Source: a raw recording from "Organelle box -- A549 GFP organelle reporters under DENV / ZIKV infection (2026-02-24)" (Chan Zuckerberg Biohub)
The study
Live human A549 lung adenocarcinoma cells, each well carrying one GFP-tagged organelle marker, were imaged in 3D every 6 h on a spinning-disk confocal. There were four conditions: two uninfected replicate wells, Dengue virus and Zika virus.

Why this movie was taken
It is one field of uninfected well A6, a control for the infected wells with the same marker. The PEX3 set has 17 uninfected, 9 Dengue and 9 Zika fields; fields of one well may overlap and are not independent replicates. Left panel: GFP-tagged PEX3, a peroxisome marker, as a maximum projection that may not span the cells' whole depth. Right panel: label-free phase of the same field, one plane, reconstructed from brightfield. Scale 0.352 µm per pixel. There are only 4 frames, at 0, 6, 12 and 18 h after the first; cells can move, divide or detach unseen between them. Filming began a few hours after virus was added to the infected wells; no virus dose is given. Fluorescence is shown at reduced size with fixed contrast and gamma 0.7, and the brightest parts can saturate. Bleaching, drift and focus are uncorrected. Machine-predicted nucleus and membrane channels are not shown.

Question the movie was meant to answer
Without virus, do the number, brightness and distribution of PEX3-GFP signals, and the cells' shape and density, change over 18 h, and if so how?

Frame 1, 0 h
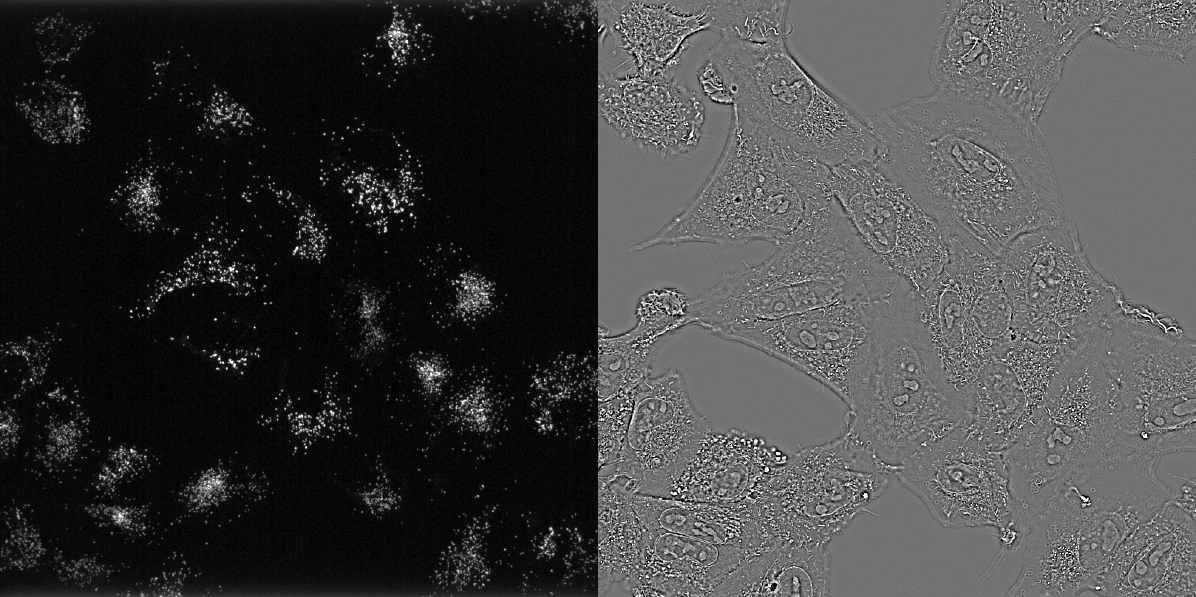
These A549 cells, an epithelial line from lung adenocarcinoma, carry GFP on PEX3, a peroxisomal membrane protein. In other work, PEX3 docks PEX19, which delivers newly made membrane proteins, so it supports peroxisome assembly and maintenance. Peroxisomes shorten very-long-chain fatty acids, make ether-lipid precursors, handle hydrogen peroxide and host MAVS for antiviral signalling; flaviviruses are reported to reduce their number. This virus-free field tests how much peroxisomes and cell density change over 18 h through growth and culture alone.

At the start the cells look healthy: most are flat and spread, with clear nuclei and nucleoli, and touch neighbours in a patchy sheet with open substrate still available. Peroxisomes appear as separate puncta, with little diffuse GFP, so most visible PEX3 is on organelles. They gather beside or around the nucleus and thin toward the edge, probably because they ride microtubules that converge there. In the large spread cell, they crowd one side of the nucleus as coarse, bright puncta, whereas several neighbours hold dense, finer clusters. That variety may reflect PEX3-GFP level, cell thickness or peroxisome growth and division; overlap in the projection also makes packed clusters uncountable. A few small rounded or shrivelled bodies at cell margins may be dying cells or fragments.

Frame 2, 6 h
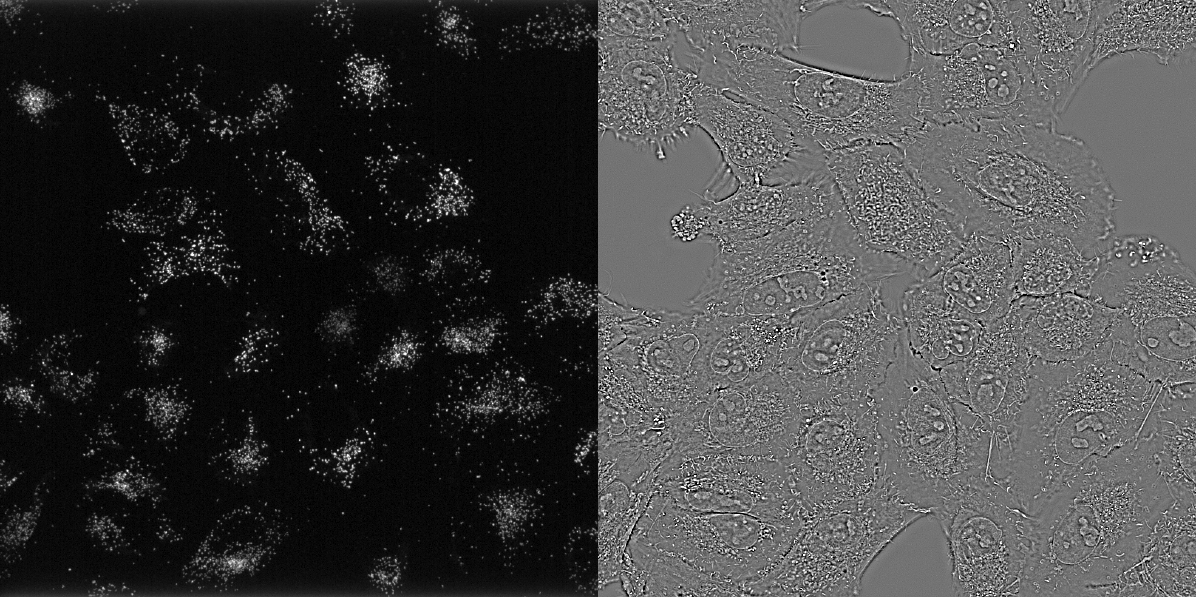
The cells have migrated and spread into a fuller sheet, roughly halving the bare substrate from about 24% to 11% of the field. Several nucleated cells now fill the enclosed bay left of centre. The upper and lower openings have shrunk, and the large spread cell has pushed a broad lamella into the wide gap beside it, while the left-edge opening is almost unchanged. The field looks more crowded, probably through both migration and division, but no mitotic figure is evident and cells can enter from outside the field.

Peroxisomes have been redistributed without obvious loss. In the large spread cell, the coarse cluster below the nucleus now sits mainly to one side of it, probably because microtubule motors, or a shift of the microtubule centre, moved it as the cell changed shape. The faint, two-lobed PEX3 signal near the centre, which at 0 h lay between two adjacent nuclei, is now two separate faint clusters, one beside each of two neighbouring nuclei. The pair of nuclei therefore already existed at 0 h, and no division between the frames is needed to explain it. Their shared low level would fit sisters from an earlier division, or two nuclei of one cell that separated later, though both are guesses. The brightest puncta are slightly dimmer, which bleaching or focus could explain. PEX3 stays punctate, so its peroxisomal localization appears preserved.

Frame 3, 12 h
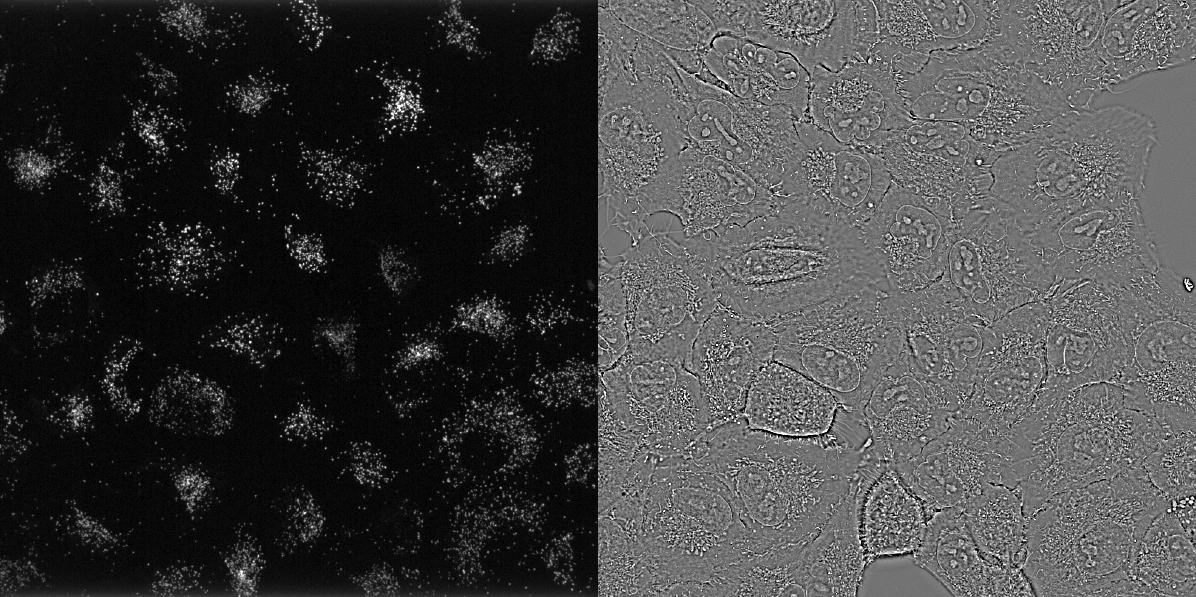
The uninfected sheet has nearly closed, with bare substrate down from about 11% to 3% of the field: cells fill most of the left-hand gap and the upper opening, while a broad lamella reaches roughly 13 µm further into the remaining space at upper right. More nucleated cells are packed into the field, probably from division plus migration.

Two cells have retracted into thick polygons with sharp borders and no clear nucleus. The upper one holds fine PEX3 puncta throughout its body rather than in a cluster beside the nucleus. Mitotic rounding would explain this, but stress retraction or crowding could too: no chromosome plate is visible, and its peroxisomes are not gathered into two polar groups, as they are at the spindle poles of dividing HeLa and HEK293 cells (PMC2633614). Above it, a flat cell with scattered peroxisomes has a bar-like nucleus about 30 µm long. A nucleus of the same length, with nucleoli, lay at nearly the same place at 0 and 6 h, so this is probably an elongated interphase nucleus in a contracted cell; a metaphase plate would be much shorter.

Peroxisomes remain abundant and punctate. They have spread more widely around the nuclei in the large lower-right cells, while several upper cells hold compact clusters. The two dim cells remain dim, so PEX3-GFP level looks like a lasting cell trait, though this does not prove they are sisters.

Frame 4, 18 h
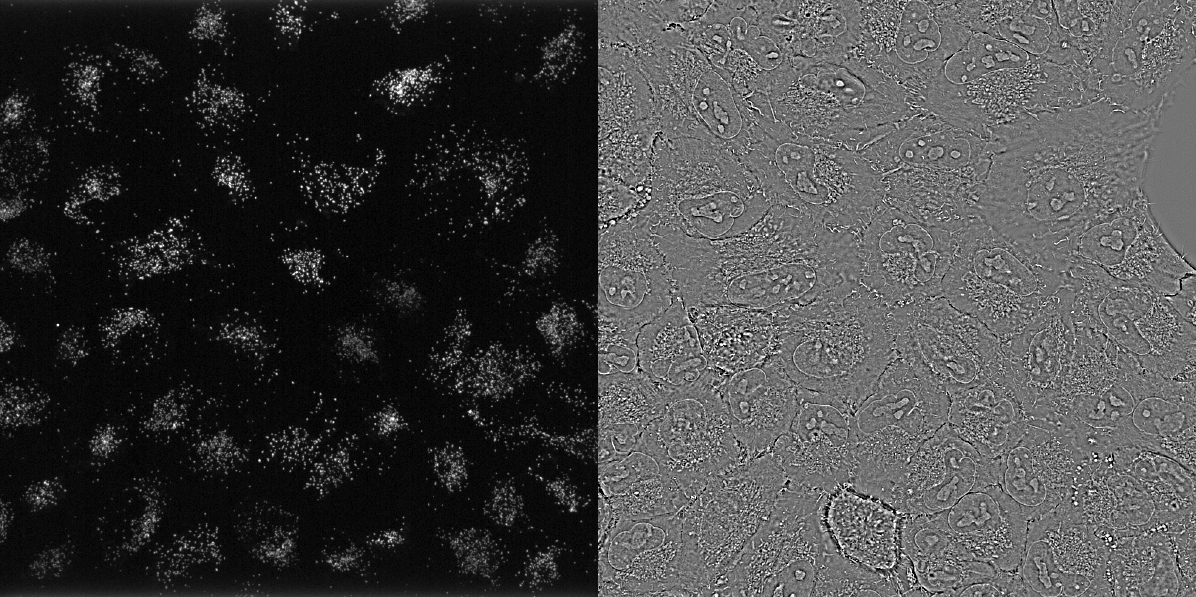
The uninfected cells have become a nearly continuous sheet: the small lower opening has closed, and only a remnant of bare substrate, about 2% of the field, is left at upper right. There the lamella now meets the neighbours above, while its outer margin has hardly moved, so the gap narrowed mainly from its upper end. Where the upper thick polygon stood, two smaller nucleated cells with similar fine PEX3 puncta now lie side by side. They are probably its daughters: their puncta match the polygon's in brightness, and together they hold about as many resolved puncta (roughly 120 against 105). This supports mitotic rounding, although migration in the 6 h gap could also explain them. A thick polygon remains near the lower site, with similar puncta number and brightness; if it is the same cell, it has lasted too long for ordinary mitosis, so this shape does not by itself mean division.

Peroxisomes stay numerous and punctate, gathering beside the elongated nucleus of the mid-left cell. In the lamellar edge cell, by contrast, a cluster that was compact at 12 h has loosened, and the typical puncta distance from its centre has grown from about 10 to 14 µm. The dim pair is still dim. Over 18 h, growth and crowding reposition peroxisomes without collapse or diffuse PEX3. Resolved puncta rose by only about a third while cell number rose more, so PEX3 signal per cell may have fallen modestly; overlap prevents exact counts.

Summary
A549 cells grow as a migrating epithelial sheet, and each keeps a population of peroxisomes that is probably carried along microtubules. PEX3-GFP marks these organelles' membranes. At 0 h, flat cells formed patchy groups around open substrate, with peroxisomes mostly gathered beside nuclei. By 6 h, cells occupied the large bay on the left, and the large spread cell had shifted its coarse peroxisomes to one side of the nucleus. By 12 h, the sheet was nearly closed and two cells had thickened into polygons. The upper polygon held fine peroxisomes throughout its body. By 18 h, two smaller nucleated cells occupied its place, probably daughters, while a polygon persisted at the lower site. Only a small gap remained at upper right, bordered by a cell whose peroxisome cluster had loosened since 12 h. Crowding probably came from both division and migration, since cells can enter unseen. PEX3 stayed punctate throughout, consistent with preserved peroxisomal targeting, while the clusters moved, spread or gathered from cell to cell.

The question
Partly. Without virus, cell density clearly rises: bare substrate falls from about 24% of the field at 0 h to 11%, 3% and 2%, nuclei rise by eye from roughly 25–30 to 45–50, and many cells take on smaller, more closely packed outlines. Resolved PEX3 puncta rise by about a third and total GFP by about a fifth, both less than cell number. PEX3 signal per cell therefore probably falls modestly, through division, bleaching, or thicker crowded cells whose puncta overlap or lie outside the projection; true peroxisome number per cell cannot be counted. Typical punctum brightness is nearly steady (about 7% lower), and the very coarse, bright puncta become less common, which bleaching, focus or cell turnover could explain. Distribution changes in individual cells without one shared direction. Two other uninfected fields, one from each well, also filled in, with puncta up by about 30% and 55%. Comparisons with infected wells should therefore be adjusted for density and time; a mild per-cell decline alone would not show a viral effect.

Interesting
1. A dim, two-lobed PEX3 signal lay between two adjacent nuclei at 0 h, followed by two dim neighbouring cells from 6 to 18 h. PEX3-GFP level may be inherited through division or fixed by clonal expression. Persistence is moderately convincing; sisterhood is uncertain, since any division came before filming. Frequent imaging with lineage tracking and an independent peroxisome stain such as PMP70 would separate low tag expression from few peroxisomes.

2. Peroxisomes filled the upper polygon at 12 h, before two similar cells appeared there with about half its resolved puncta each. Dispersal could help share them between daughters, although in HeLa and HEK293 cells peroxisomes instead gather at the spindle poles (PMC2633614). Confidence is moderate to low, because division was not seen and the other polygon persisted. Five-minute imaging with a DNA dye, counting puncta in both daughters, would test this.

3. In the spreading edge cell, peroxisomes were compact at 12 h and scattered at 18 h, while they stayed compact in many crowded cells. Cell area may influence their transport. Confidence is low, since flat cells also project differently and this is one cell. Micropatterned cells of fixed area, imaged in 3D with and without microtubule depolymerization, would test it.

